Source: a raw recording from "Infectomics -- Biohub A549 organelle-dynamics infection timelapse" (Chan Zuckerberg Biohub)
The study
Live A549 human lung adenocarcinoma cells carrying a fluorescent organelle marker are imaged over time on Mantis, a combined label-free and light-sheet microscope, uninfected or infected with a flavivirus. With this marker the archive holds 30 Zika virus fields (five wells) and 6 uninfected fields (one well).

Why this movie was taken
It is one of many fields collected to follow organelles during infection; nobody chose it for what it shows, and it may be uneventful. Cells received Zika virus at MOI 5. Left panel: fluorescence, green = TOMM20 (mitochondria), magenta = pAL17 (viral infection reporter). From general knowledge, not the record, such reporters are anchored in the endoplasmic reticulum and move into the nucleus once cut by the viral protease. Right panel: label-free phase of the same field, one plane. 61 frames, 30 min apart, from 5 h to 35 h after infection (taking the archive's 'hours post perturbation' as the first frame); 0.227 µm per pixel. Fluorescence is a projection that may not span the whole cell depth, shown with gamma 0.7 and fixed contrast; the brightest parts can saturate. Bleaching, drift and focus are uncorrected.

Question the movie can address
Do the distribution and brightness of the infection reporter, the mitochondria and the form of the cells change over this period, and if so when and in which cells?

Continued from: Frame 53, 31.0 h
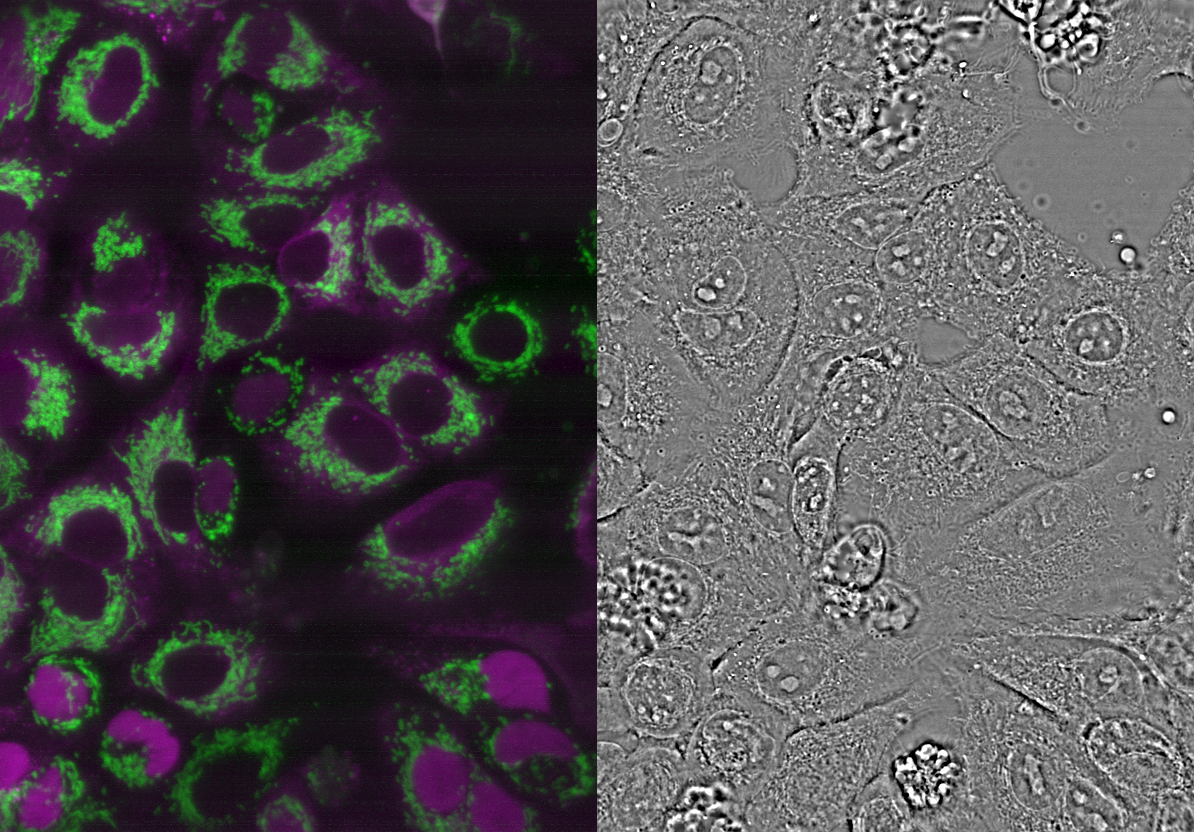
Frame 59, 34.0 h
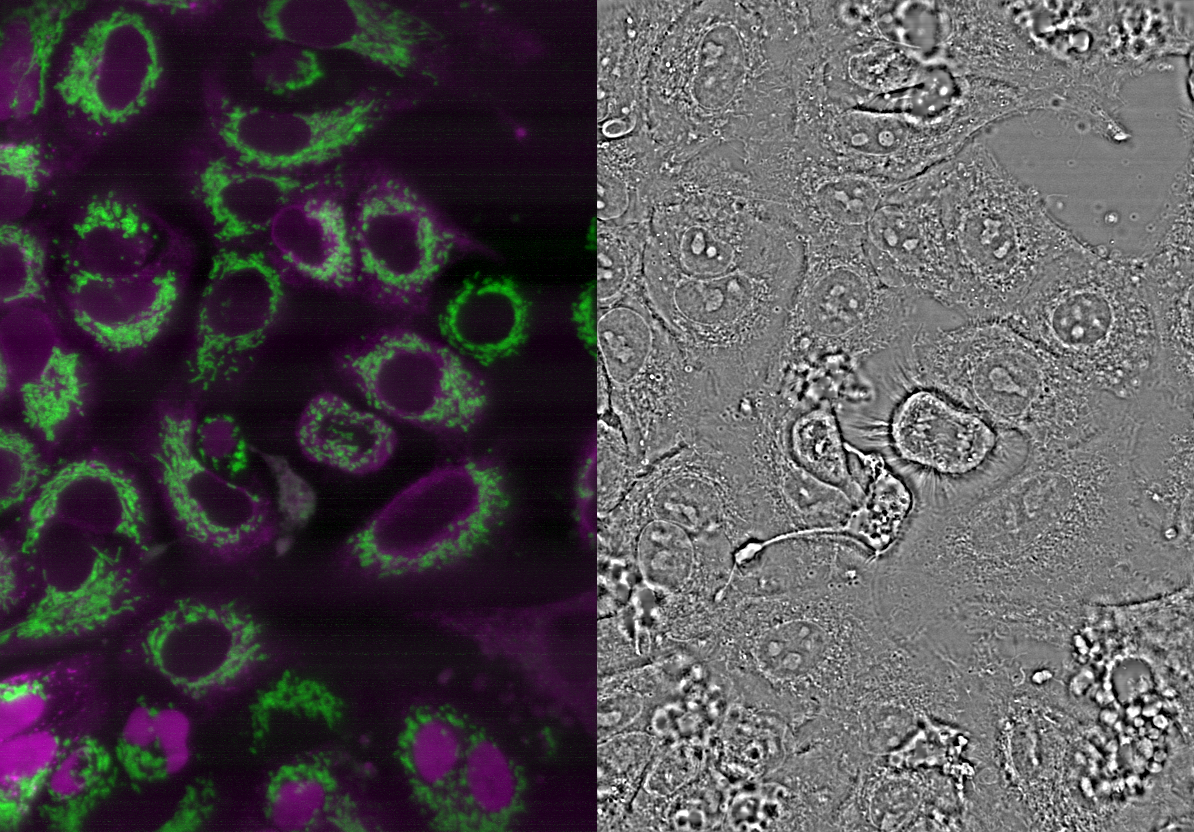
Infection outcomes now diverge: strongly reporter-positive cells keep dying while low-reporter cells still divide. One of the two indented bright nuclei at lower left, ringed by mitochondria, is intact at 32.5 h but gone by 33.0 h, with blebs in its place. At lower right, adjacent reporter-bright cells become a blebbing cluster by 34.0 h. Intact to collapsed within a frame or two again fits a long infection with a brief apoptotic-type end.

Death is not confined to the brightest cells. A small central cell with moderate nuclear pAL17 and sparse, short mitochondria blebs at 33.0 h and loses its fluorescence by 33.5 h. Its similar neighbour is shrinking, so mitochondrial loss may also mark failing cells.

A central dim-nucleus cell instead rounds up at 33.5 h and stands on retraction fibres, with mitochondria scattered around a central region, probably early mitosis. Another low-reporter cell near the lower edge rounds at 31.5 h and flattens by 32.0 h, probably after dividing. Such cells are presumably uninfected or earlier in infection.

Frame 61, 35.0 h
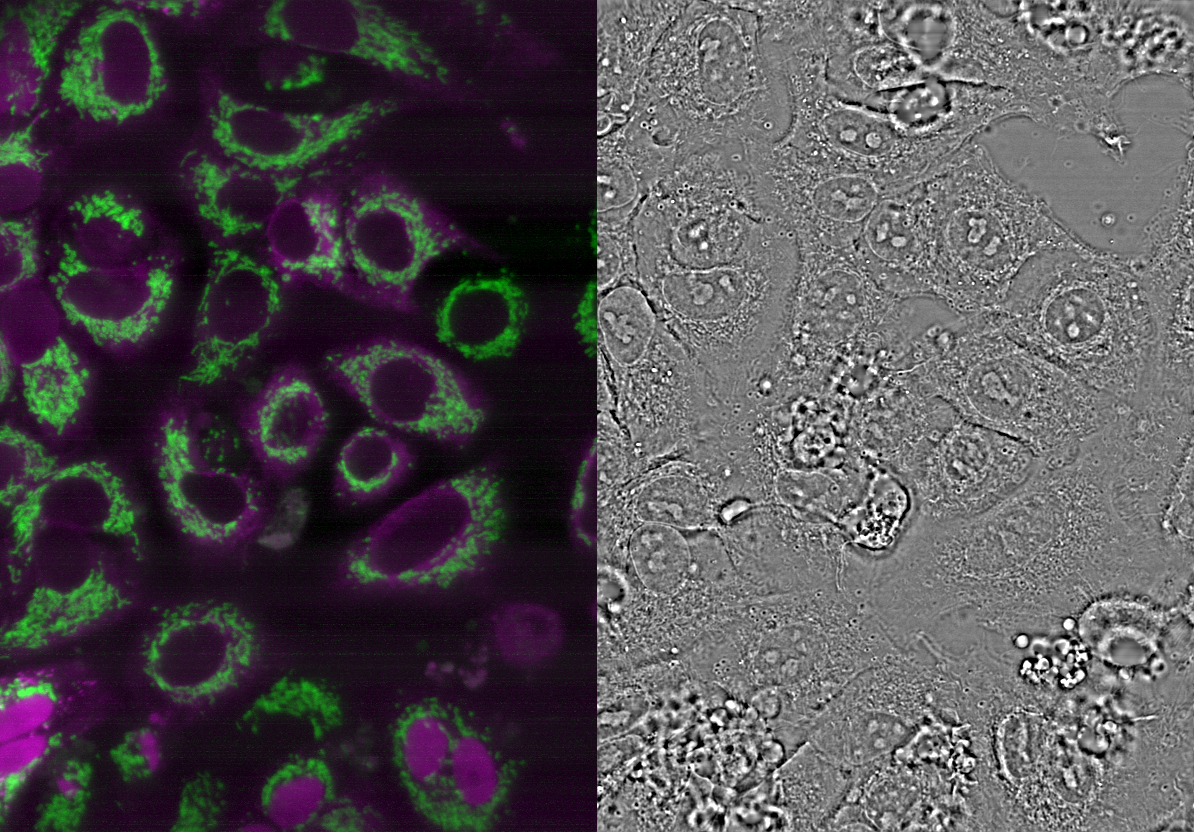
Division and death end the movie side by side. The central low-reporter cell was indeed in mitosis: it has split by 34.5 h, and by 35.0 h both daughters are flattening, with mitochondria ringing dim, re-formed nuclei. One daughter is clearly smaller in the projection, through unequal division or slower spreading.

The shrinking cell with moderate reporter and sparse mitochondria loses nearly all fluorescence and becomes blebs, confirming that it was failing. At lower left, a deeply lobed, reporter-filled nucleus is intact at 34.5 h but only a fragment by 35.0 h, while very bright nuclei that have moved in from the field edge remain intact beside it. At lower right, a spread cell with diffuse pAL17 and little visible TOMM20 contracts into a ball; death is likelier than mitosis, but unproven.

Over the movie, nuclear pAL17 rises in a subset of cells, first at about 9–11 h and in others into the following hours; nuclei become indented, and collapse follows some 5 to 19 h after the rise in the cells that can be followed. Productive infection fits best, yet several bright nuclei survive, and without viral staining the cause remains inferred.

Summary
A549 cells enter exposure with spread bodies and threadlike TOMM20-marked mitochondria, and they keep cycling. Many divide between 7 and 16 h, so the virus imposes no evident early cell-cycle block. If pAL17 works like similar reporters, viral protease made at the ER should release it into the nucleus. Nuclear signal is modest early, as in uninfected cells. From about 9–11 h it rises in two lower-left cells while their ER signal falls, reaching three to four times the surroundings by 13 h; one giant-cell nucleus follows by 13 h and the slender cell by about 15.5 h.

Mitochondria then clump beside some reporter-filled nuclei, which become indented by 20.5 h. The giant binucleate cell blebs at 18.5 h and loses its fluorescence by 20.5 h. More cells collapse from 21.5 h, and losses cluster at 25–35 h. The end is abrupt: intact cells become blebbed, nearly non-fluorescent remains within a few frames, as expected of apoptotic-type collapse followed by leakage. Low-reporter cells keep extended mitochondria, and one divides at 34.5 h. Productive infection with delayed death fits best.

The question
Largely answered: all three features change, but unevenly. Nuclear pAL17 begins to exceed the cytoplasm at 9–11 h in the first cells; in counts every 2.5 h, 7 to 11 of about 30 detected nuclei were over 2.5 times their surroundings from 17.5 to 25 h. By 35 h many of those cells are gone, while a few bright nuclei remain at the lower edge. Mitochondria clump in some reporter-bright cells and become sparse in some failing ones, but stay extended in many dim-nucleus cells. Field-wide TOMM20 fades by about 40%, as it does in uninfected fields, so that fading is not an infection effect. Rounding before 16 h is largely mitotic; blebbing collapse is clear from 18.5 h, though a beaded body at the lower-left corner may be an earlier death at 13 h. Two uninfected fields from one well showed at most one nucleus that bright at any sampled time, no wave of blebbing deaths in the sampled frames and mitoses to the end; an infected field from another well showed the same nuclear filling and collapse. Infection is therefore the likely cause, but no viral staining confirms it cell by cell.

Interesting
1. Two reporter-filled nuclei empty and refill. The slender cell's halves at 21.5 h as its cytoplasm brightens and recovers by 22 h; the elongated lower-left cell's drains from about 18 to 21.5 h and refills by 23 h, with its nuclear outline intact in phase. The envelopes may have ruptured and resealed. Confidence is moderate for the slender cell, lower for the other. Imaging an independent nuclear-import reporter with a rupture marker such as cGAS or BAF every few minutes would test this.

2. Bright nuclei become kidney-shaped around clumped mitochondria, and some of these cells die hours later. In other work the nucleus becomes bean-shaped beside Zika's juxtanuclear ER compartment (PMC8699624), so the same may be pressing here. The indentation is clear; its cause in these cells is inferred. Staining NS3, double-stranded RNA and ER after live tracking, or correlative electron microscopy, would show what fills the hollow.

3. A lower-left cell gains nuclear reporter from about 10 h, enters mitosis at about 14–14.5 h, and its daughters refill brightly by 16.5 h. Its gain before division, with loss of ER signal, favours an infected cell dividing over merely inherited high expression. Confidence is moderate, from one lineage. Lineage tracking with viral RNA staining, a protease-dead reporter and an NS2B-NS3 inhibitor would test this.

